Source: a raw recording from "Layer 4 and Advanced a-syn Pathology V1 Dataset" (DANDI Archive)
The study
Alpha-synuclein preformed fibrils, which seed Lewy-like aggregates, were injected into mouse primary visual cortex (V1). Neuronal calcium was imaged there in living mice, in Scnn1a-Cre:GCaMP8s animals at 3-6 months after injection and in Thy1-jRGECO1a animals at 11-13 months.

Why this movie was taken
It is one of many recordings collected to follow V1 activity, here a spontaneous run (not a visual stimulation run) in mouse 1270, 3 months after injection. The file does not say whether this mouse got fibrils or was a control. Two-photon imaging of GCaMP8s, a calcium indicator mainly in layer 4 excitatory neurons; it brightens when they fire and does not label aggregates. Left: fluorescence, fixed contrast. Right: same field, dF/F against each pixel's 30th percentile in this clip, 0% (black) to +132% (white); fine speckle is noise, embossed edges are tissue motion. Excerpt of raw frames 1834-2433 of 3000 at 10 Hz, 4 averaged per frame (0.4 s per frame, 150 frames, 0-59.6 s), so faster events are blurred. Frames were rigidly aligned and smoothed; bleaching was not corrected. Spatial scale not recorded; the view may be rotated or mirrored.

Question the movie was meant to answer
Without a visual stimulus run, which cells in this field change in brightness, when, how often, and are the changes separate or shared between cells?

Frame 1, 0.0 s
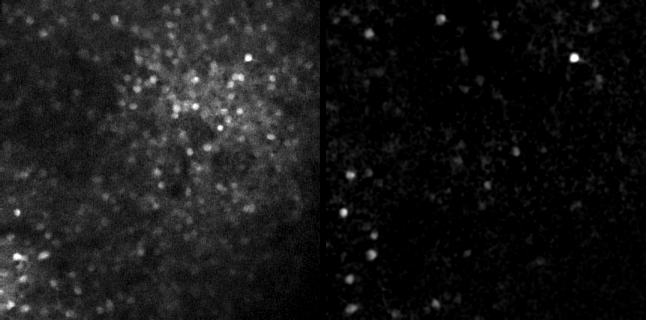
These are layer 4 excitatory neurons of mouse primary visual cortex, the cells that receive much of the thalamic input and pass it to other layers through local recurrent synapses. When one fires, voltage-gated channels admit calcium, which binds GCaMP8s and raises its fluorescence; the signal then falls over a few hundred milliseconds or more as calcium is cleared, so each 0.4 s frame reports recent spiking rather than single spikes. With no stimulus run, firing should reflect ongoing thalamic and cortical drive and the animal's state. The experiment asks whether seeded alpha-synuclein pathology alters this activity, but aggregates are unlabelled and this mouse's treatment is unknown.

At the start the population is sparsely active. One neuron on the flank of the large, densely labelled patch is far above its own baseline, while most of its equally bright neighbours in that patch stay near theirs, so resting brightness here probably reflects indicator level or steady calcium more than current firing. A looser scatter of somata in and around the second labelled group, at the field's edge, is moderately raised, as are a few isolated cells elsewhere. Whether these cells fired together or are at different points of separate transients cannot be told from one frame.

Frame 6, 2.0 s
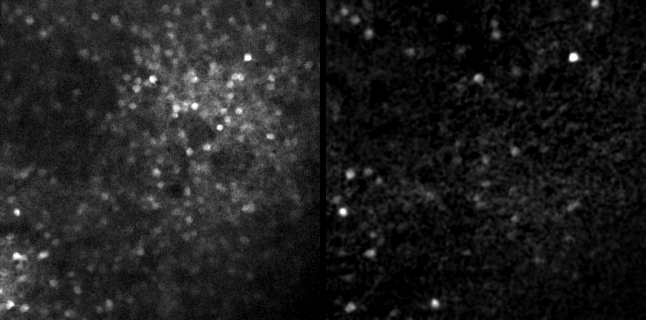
Activity turns over cell by cell, without a shared burst. The strongly active neuron on the flank of the dense patch and another near the second labelled group stay high throughout. GCaMP8s signals in other work fall within a few hundred milliseconds or so after brief firing, so these cells are probably firing repeatedly or holding raised calcium rather than showing the tail of one burst.

Around them, cells move in opposite directions. A neuron on the other side of the patch climbs stepwise from about 0.8 s and is clearly brighter by 2.0 s, which suggests accumulating spikes, while an isolated cell beyond the patch and several near the second group fade as calcium clears. Another cell within the patch rises briefly around 1.2–1.6 s and falls again. Such staggered timing argues for largely separate inputs to individual cells.

A faint diffuse rise across the patch could be shared neuropil activity, but the embossed texture at 2.0 s means tissue motion may explain part of it.

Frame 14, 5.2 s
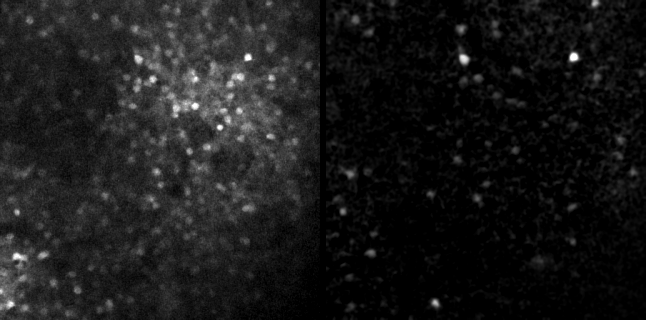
A single neuron on the edge of the dense patch switches on: it is near baseline at 4.0 s, clearly raised by 4.8 s and brighter still at 5.2 s. Calcium entry over two or more successive frames suggests a burst or run of spikes. A nearby soma at the patch margin was already modestly raised by 4.0 s, but most neighbours do not follow, so any shared local input recruited few cells.

Other cells keep their own time courses. The persistent flank neuron remains high for the whole interval, strengthening the case for sustained firing or slow calcium clearance. The strongly active cell near the second labelled group fades over these seconds, so its high state was temporary. The neuron that had climbed by 2.0 s dims, then flares again at 4.0–4.4 s to at least its earlier level, together with a close neighbour; both have faded by 5.2 s. A brief input shared by that pair is possible.

The diffuse patch signal rises at about 4.0 s and is lower by 5.2 s; this may be shared neuropil activity, but tissue motion from 3.6 s leaves that uncertain.

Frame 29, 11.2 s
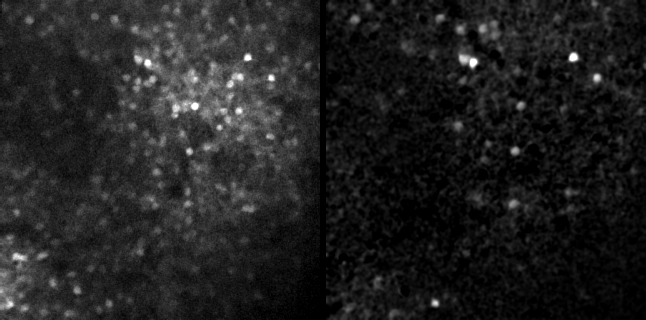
Layer 4 neurons keep switching on at their own times, and by 8–10 s more of them are raised at once than before, many for several seconds. Of the two strongest cells at 5.2 s, on opposite sides of the dense patch, one stays high throughout, while the other loses a third of its signal at once, holds a plateau to about 9 s and sags by 10.0 s. A neuron inside the patch rises over 5.6–6.0 s and stays raised. Another, near the persistent cell, jumps by 8.0 s, stays strong at 9.2 s and then declines. A third, farther into the patch, is highest around 9–10 s. Such long plateaus probably reflect repeated spiking, with calcium re-entering before it is cleared.

The sagging edge neuron fires again from 10.4 s. The soma touching it is still at baseline then, begins to rise at 10.8 s and is very bright at 11.2 s, which suggests a strong burst. Because the first cell leads by a frame, signal spilling from its neighbour cannot explain its return; shared input or one cell exciting the other could. Background across the field rises slightly at 11.2 s, as neuropil activity or motion could produce, but most somata are not recruited.

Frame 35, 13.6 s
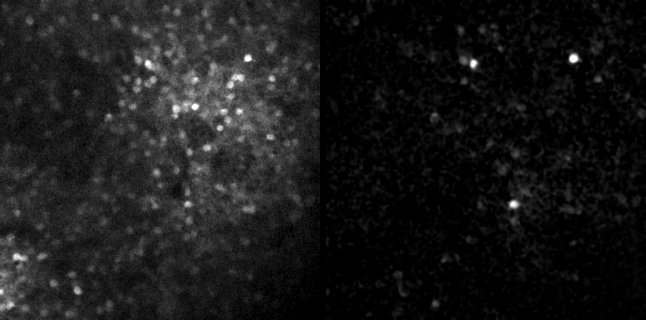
The active set narrows: most neurons raised at 11.2 s wind down while one new cell switches on. Several cells in and around the dense patch, and an isolated one near the second labelled group, dim over about 1–2 s. This is probably calcium being cleared as firing slows or stops; the gradual fall could include a few late spikes.

The persistent flank neuron stays high. So does the cell that lit up at 11.2 s, which makes sustained firing more likely than one brief burst. Its touching neighbour declines steadily meanwhile, so signal spillover alone does not explain that neighbour's rise.

At the patch's far margin, a neuron that had sagged from a modest level jumps at 12.8 s and holds through 13.6 s, suggesting renewed, stronger firing. A faint diffuse rise surrounds it at 12.8–13.2 s and then weakens, possibly local neuropil activity, though slight motion or out-of-focus signal could contribute. Few nearby somata join in, so recruitment remains sparse.

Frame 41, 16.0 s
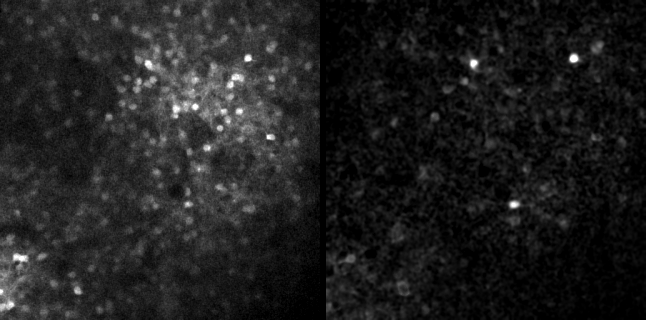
Activity across the field quietens and then partly recovers, the clearest shared change so far. From 14.4 to 15.2 s fluorescence drops by about 15% nearly everywhere, by similar fractions in dense and sparse tissue, and it returns at 15.6–16.0 s. A brief fall in common drive to layer 4 and its neuropil could do this. The near-uniform loss also fits a focal shift or some change in light reaching or leaving the tissue. Blood absorption is possible, although in V1 neurons carrying calcium-independent GFP the average change at running onset was only about 1% (PMC12119086).

Two distant neurons, the one that lit up at 11.2 s and the one that jumped at 12.8 s, follow this dip: they lose roughly 30% and 37% of their fluorescence by 15.2 s, then brighten again. That is about twice the background loss, so firing probably slackened and resumed, although the shared timing leaves part of it open to the same artefact. The first cell's touching neighbour instead fades out and barely recovers, and the persistent flank neuron stays at the top of the display range, where a dip could be hidden.

By 16.0 s, a few somata near the second group and around the dense patch rise, but no broad burst follows.

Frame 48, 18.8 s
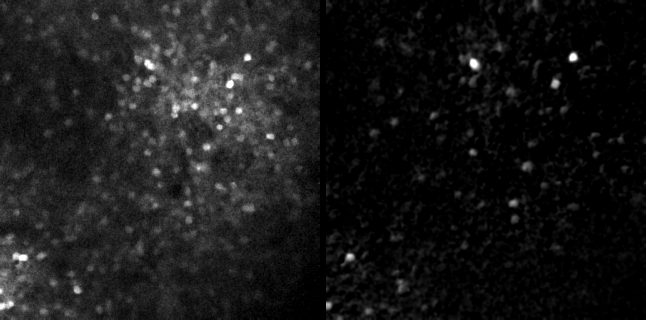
Layer 4 activity again passes between individual neurons rather than building into a population burst. The far-margin neuron that jumped at 12.8 s stays strong through 16.8 s, then fades progressively to less than half that level by 18.8 s. A decline this slow, lasting longer than typical GCaMP8s decay, suggests that its firing tapers off rather than stopping at once.

Meanwhile, a patch neuron near the persistent flank cell appears at 16.8 s, peaks at about 18.0–18.4 s and has halved by 18.8 s, as a run of spikes ends. Another, deeper in the patch, rises at 16.4–16.8 s and then partly subsides. A soma in the second group also brightens by 16.8 s and strengthens further by 18.8 s. Below the patch, a further neuron begins a gradual climb. The persistent cell and the one that lit up at 11.2 s remain high.

Diffuse signal rises at 16.4–16.8 s and then drops, while these cells diverge, so any shared drive does not dictate their individual firing. Tissue motion from about 17.6 s leaves the diffuse drop and the weaker somatic changes uncertain.

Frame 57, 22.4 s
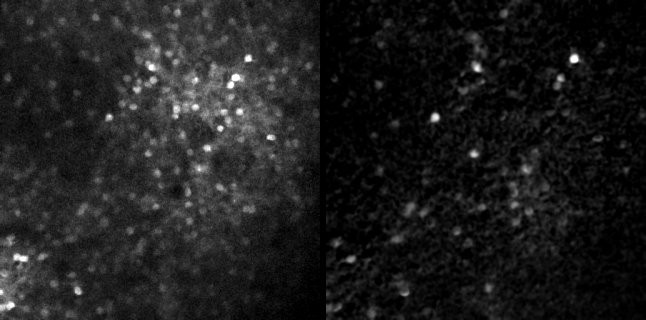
Layer 4 activity keeps passing between individual neurons, with gains and losses overlapping rather than aligned. At the dense patch's margin, away from the persistent flank cell, a weakly raised neuron is clearly active by 20.8 s and remains so at 22.4 s. It is a different cell from the far-margin neuron that had just faded, so one falls back as the other takes over. A second neuron, beyond that margin, continues the climb it began earlier, peaks near 19.6 s and holds most of that level, which suggests repeated spiking.

Meanwhile, the cell that lit up at 11.2 s fades from about 19.6 s but stays partly raised, so its firing probably slackens rather than stops. The patch neuron near the persistent cell also declines, as an adjacent soma becomes more active by 22.4 s. The second-group soma weakens by 20.8 s, while the persistent cell stays high.

At 22.4 s, diffuse signal rises around several weakly active somata beyond the patch. This could be local shared neuropil input, but motion or a focal shift is also possible.

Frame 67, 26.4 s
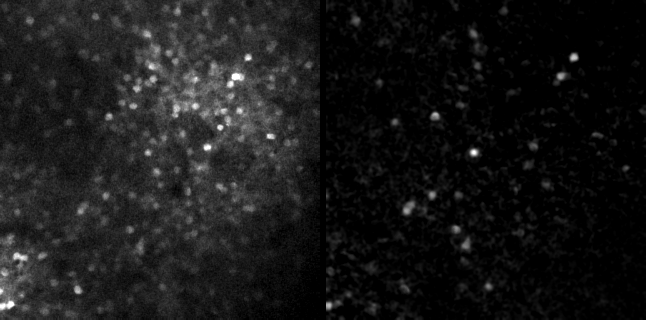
Individual layer 4 neurons still set their own timing, but the interval closes with a wide dimming and the first real decline of the persistent flank neuron. A neuron beyond the dense patch's margin, the one that peaked near 19.6 s, climbs again from 22.4 to 24.4 s and then stays very bright, suggesting that it fires faster and keeps firing. The soma adjacent to the patch neuron that had declined near the flank cell jumps at 23.6 s and then fades to about half, a burst with a slow tail. The active cell at the margin strengthens briefly and then weakens, and another in the patch fades progressively.

Two neighbouring somata lower in the patch peak in turn, one around 23.2–23.6 s and the next around 24.4–25.2 s, before both subside. Relayed excitation is possible, but independent inputs could give the same order. The diffuse rise seen around them at 22.4 s does not grow into a local burst.

By 26.4 s the diffuse signal is dropping nearly everywhere, and the flank neuron has lost about a third of its signal, more than the background, so its own firing is probably slackening. For the wider fall, reduced shared drive, a focal shift or blood absorption remain possible. The brightest climbing cell is still strong, so firing has not stopped throughout the network.

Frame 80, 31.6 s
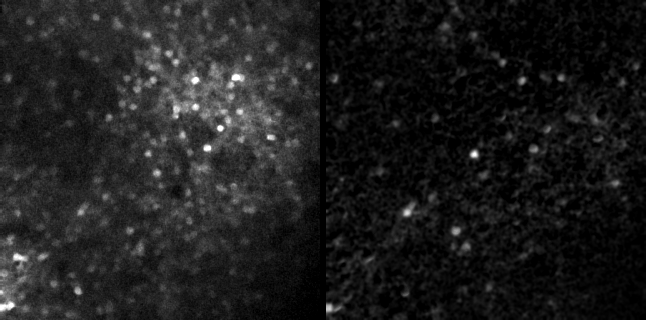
Two of the strongest layer 4 neurons wind down together while others stay active: the persistent flank cell and the neuron at the opposite margin of the dense patch. Both are raised at 27.2 s and fade through 28.0–28.8 s; by 30.0 s the flank cell is close to baseline, after at least 26 s of strong signal, and the marginal cell is only weakly raised. Neither recovers when diffuse signal returns at 30.8–31.6 s, so reduced firing explains their fall better than a field-wide artefact. The overlap could reflect loss of shared input or coincidence.

The neuron now brightest lies below the patch and is the one that climbed over 17–25 s. It dips at 29.2–30.0 s and rebounds. A soma lower in the field fades to about 28.0 s and then returns to strong signal by 31.6 s, suggesting renewed firing. Within the patch, another neuron flickers on from 28.8 s and is clearly brighter by 31.6 s.

Diffuse signal rises below the patch at 28.0–28.8 s and is gone by 30.0 s. Because it begins locally while most of the field is dim, brief neuropil activity is plausible. The wider rise at 31.6 s carries rim-like texture, so motion may contribute.

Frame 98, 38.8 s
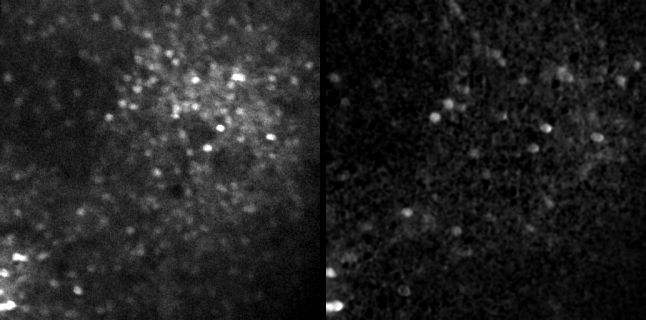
The active set of layer 4 neurons turns over: a long-active cell finally falls silent or nearly so while others switch on. The neuron below the dense patch, bright since about 19 s, stays strong to about 35.6 s, weakens by 36.4 s and is faint by 37.6 s. Its high calcium, like the flank cell's, was reversible, as expected if sustained firing wound down. The strong soma lower in the field holds to about 36.4 s, then declines.

Within the dense patch, two neurons peak separately, near 34.0 and 36.4 s. By 37.6 s, the marginal neuron that had wound down by 30 s fires again, another within the patch brightens clearly, and both stay raised; a neighbour of the marginal cell follows by 38.8 s. Shared input could link some of these onsets, but most somata do not join. In the second group, one soma is strong from about 34.0 s and another appears by 38.8 s.

Diffuse signal also rises at 38.8 s; softer somata suggest a focal shift, so neuropil activity is uncertain.

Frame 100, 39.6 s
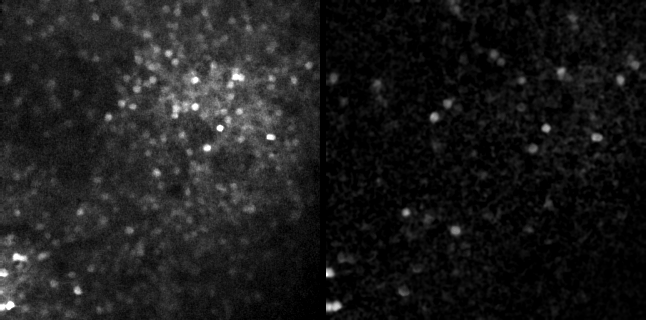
Most active layer 4 neurons hold their raised calcium while the diffuse signal around them falls away, so their activity does not depend on that background rise. The bright cells within the dense patch, the marginal neuron and the strong somata of the second group all persist through 39.6 s. The marginal cell's neighbour dims somewhat, and weaker spots beside the pair largely disappear.

The diffuse rise seen at 38.8 s fades by 39.6 s as somata regain compact outlines. This strengthens the case for a brief focal shift or tissue motion, although a short neuropil event would also have time to decay.

One neuron between the patch and the second group is weak at 38.8–39.2 s and clearly brighter at 39.6 s, against the falling background, which suggests a new run of spikes. An isolated soma beyond the patch rises more faintly. Neither onset spreads to most neighbours, so recruitment remains sparse.

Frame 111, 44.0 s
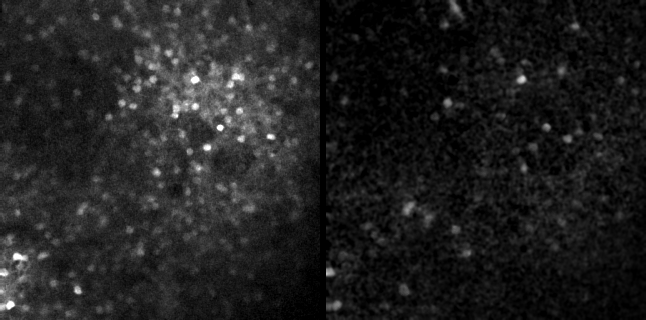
A scattered group of layer 4 neurons rises almost together at 41.2–41.6 s, the widest clustered onset so far. The strongest is a patch neuron that is weak through 40.4 s, jumps by 41.2 s, peaks around 41.2–42.0 s and is still clearly raised at 44.0 s, as a dense run of spikes followed by tapering firing would produce. About eight others jump within the same two frames, among them a neighbour of the marginal cell, two somata beyond the patch and several near the second group; most of these brighten less and fall within a second or two. Nine such jumps are more than independently timed cells would be expected to produce by chance, so a brief shared input is plausible. The diffuse signal also rises then, after a dip at 40.4 s, so motion may add to the weaker jumps, but it cannot explain the strongest.

Afterwards the cells diverge. Two bright cells across the patch fade at different times; one nearly disappears by 42.4 s and then returns, while a soma between them switches on at 43.2–44.0 s. At the margin, the bright cell winds down from 41.2 s while its neighbour stays raised, so that neighbour's signal is not just spillover. One second-group soma rebounds at 41.2 s, then declines unevenly.

The diffuse signal dips at 42.4–43.2 s and rises again by 44.0 s; softened or displaced somata keep motion a likely contributor.

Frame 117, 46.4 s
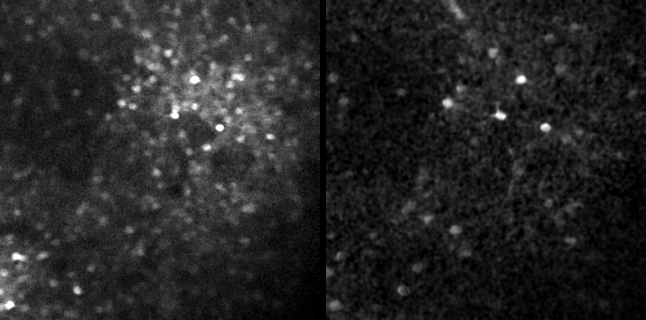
Several layer 4 neurons in the dense patch rise almost together, a second clustered onset within about 5 s and one centred on the patch. After the diffuse signal dips at 45.2–45.6 s, two somata on opposite sides of a dark, cell-free gap strengthen at 46.0 s and become very bright by 46.4 s. A weakly raised neuron at the patch's margin jumps with them, and another soma rises more modestly. The marginal cell also jumped at 41.2–41.6 s, but the two gap cells did not, so the recruited set differs between events. Brief shared thalamic or recurrent input could recruit such a subset, since most neighbours stay low. The central cell also shows a short process, probably a calcium-filled dendrite, but softer somata and a wider diffuse rise at 46.4 s mean a focal shift may exaggerate the synchrony. The start at 46.0 s makes a purely optical cause less likely for the two cells by the gap.

One patch neuron, the one that burst at 41.2 s, brightens again by 44.4–44.8 s and stays high, ahead of the group. Lower in the patch, another peaks at 44.4 s and fades, and a soma near the second group rises only around 44.8–45.2 s.

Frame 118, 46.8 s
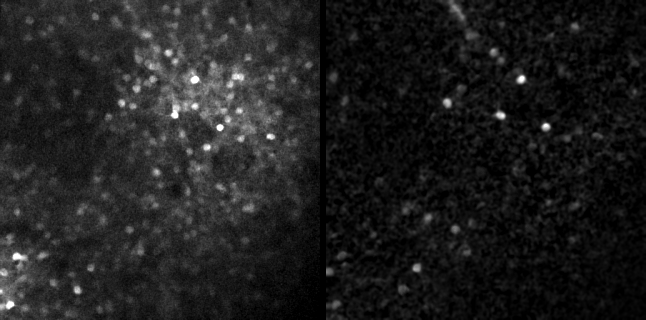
The clustered neurons in the dense patch keep their raised calcium as the surrounding diffuse signal drops. The two somata flanking the cell-free gap and the patch neuron that was already active stay very bright at 46.8 s, and the marginal cell dims only slightly. This supports real firing behind the near-joint onset, though one frame cannot separate continued spiking from calcium not yet cleared. The central cell's short process fades while its soma holds. Calcium may clear faster from a thin dendrite, but the somata also look more compact, so a focal shift ending could hide it too.

Near the second group, one soma brightens clearly against the falling background while a neighbour weakens, again favouring separate timing. At the field's edge beyond the patch, an elongated signal becomes longer. It has built up gradually since about 20 s, over tens of seconds and without sharp onsets, which fits slow tissue drift bringing a labelled process into the imaging plane better than a burst in an active dendrite; a shifted vessel edge is another possibility.

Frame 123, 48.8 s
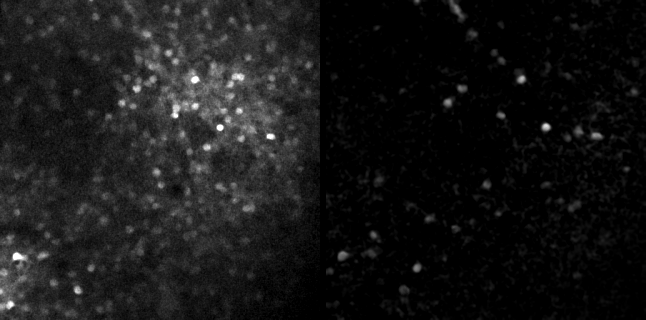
The two neurons flanking the cell-free gap part ways after their near-joint onset. The central one fades steadily from 46.8 s to a weak signal by 48.8 s, as expected if firing winds down and calcium is cleared. Its partner dips at 47.2–47.6 s, then brightens strongly by 48.4 s and stays high, which suggests renewed spiking. If a shared input started both, it did not set how long each kept firing.

Elsewhere, the patch neuron active since before that onset declines gradually. At one margin, the raised cell dims modestly while its neighbour rises at 48.0–48.4 s. At the opposite margin, a soma brightens by 47.2 s and remains raised, and two cells beside it become clearer by 48.4 s. Local shared input is possible there, but recruitment stays small. One second-group soma also strengthens by 48.4–48.8 s.

The elongated signal at the field's edge persists, longest around 48.0–48.4 s; a dendrite or a shifting vessel edge both remain possible.

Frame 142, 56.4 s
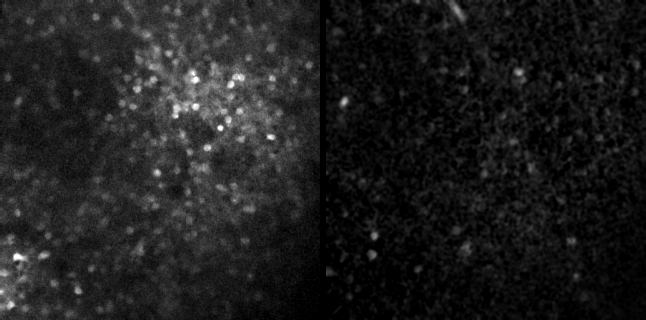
Activity in the dense patch winds down cell by cell while a few neurons outside it switch on. The partner beside the cell-free gap falls from 48.8 to 51.2 s, partly recovers by 54.0 s and is nearly at baseline by 56.4 s. A marginal neuron stays raised through 54.0 s, then fades. These uneven declines suggest tapering firing with brief renewals. In the patch neuron active since before the clustered onset, signal also sinks, while its touching neighbour brightens at 56.4 s.

Far from the patch, an isolated soma climbs from 51.2 s and stays strong from 54.0 s, probably through repeated spiking. Near the second group, one soma strengthens over 54.0–56.4 s. Another, below the patch, is clear at 55.2 s and weaker by 56.4 s.

The central cell's process reappears at 50.0 and 52.8 s while its soma is only modestly raised, so focal shifts probably govern when it is seen. The edge signal persists as somata quieten, favouring a shifted structure over a brief dendritic transient. The diffuse rise at 56.4 s recruits few somata.

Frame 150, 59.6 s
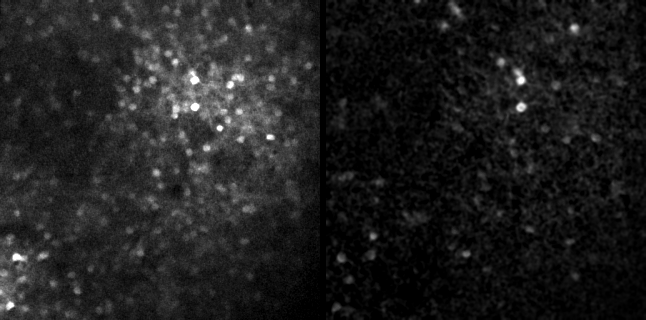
Several layer 4 neurons in and beyond the dense patch switch on within about a second at the end of the clip, a third small clustered onset. Activity is mostly low to 58.0 s. The lower cell of the touching pair leads, brightening from 58.4 s; a soma nearer the cell-free gap, another at the patch's margin and one beyond it follow and are clearly raised by 59.2 s. Brief shared thalamic or recurrent input could recruit such a subset, since most neighbours stay low, and the first cell might help to drive the rest, but so few cells could also coincide by chance.

Tissue motion around 57.6–58.4 s could blur the onset. However, the lower pair cell and the soma near the gap brighten further at 59.6 s as diffuse signal eases, which favours real, continuing spiking. The gap-side soma's ring-like signal fits calcium reported by GCaMP8s in cytoplasm around a dimmer nucleus. The pair's upper cell was already raised, so its timing is partly its own.

The isolated soma far from the patch fades steadily and is only weakly raised by 59.6 s. Over this minute, firing is thus mostly staggered, with occasional small groups sharing onsets.

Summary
Layer 4 excitatory neurons turn thalamic and recurrent input into spikes. GCaMP8s reports the calcium that follows, so a signal held for seconds probably reflects repeated firing. Over this minute a small, changing subset was active while most labelled somata stayed near baseline. One neuron on the flank of the dense patch was high from 0.0 s to about 26 s and back near baseline by 30–31 s. Another, below the patch, took over as the brightest cell from about 19 to 36 s. Other cells switched on separately, for example at 5, 11 and 12.8 s. Fluorescence fell by about 15% across the field near 15 s and less strongly over about 26–30 s, with motion or focus as possible causes. Groups of cells rose nearly together at 41.2–41.6 s (about nine, scattered), 46.0–46.8 s (mostly in the dense patch) and 58.4–59.2 s (a few). No population-wide burst appeared.

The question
The movie answers this partly. Changing cells lie in the dense patch, at its margins, near the second group and scattered between. Most changes are separate: of 61 somata that rose strongly, 27 had one episode, 23 had two and 11 had three or more. Episodes typically lasted about 3 s, ranging from under 1 s to more than 12 s. Correlations between cells average close to zero. Sharing is limited to small groups: more cells jumped at 41.2–41.6 s than independent timing predicts, 46.4–46.8 s was borderline to clear, and the last group could be coincidence. Exact spike rates and fine synchrony remain unresolved because frames are averaged over 0.4 s and motion recurs. Slow focal drift may also contribute to some gradual changes. Neither treatment nor behaviour is known, so no effect of pathology can be inferred.

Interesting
1. Very long calcium plateaus. The flank neuron stayed high for about 26 s, then recovered over about 5 s. It could have been firing persistently or clearing calcium slowly; the signal is convincing, the cause is not. Signals lasting seconds also occur in other recordings from this mouse and in another mouse, so they are not peculiar to this clip. Targeted electrical recording would separate the causes, and later staining for phosphorylated alpha-synuclein could test any link to aggregates.

2. Repeated activity in one patch neuron. The lower cell of the touching pair is raised for most of the time from 28.8 s, with surges at 41.2, 44.4–46.4 and 58.4–59.6 s alongside different partners. It might be unusually excitable or well connected, but a cell active this often will sometimes coincide with others by chance. Motion-corrected, neuropil-subtracted traces from all 3000 frames, compared with time-shuffled data, would test this.

3. Field-wide dips near 15 and 26–30 s. These could reflect falling arousal-linked drive, blood absorption or focal shift; confidence in a neural cause is low. The 15% size at 15 s is well above the roughly 1% average change seen at running onset with calcium-independent GFP in V1 (PMC12119086), and similar abrupt dips occur in other recordings of this dataset. A calcium-insensitive reference fluorophore, with pupil and running records, would help separate them.

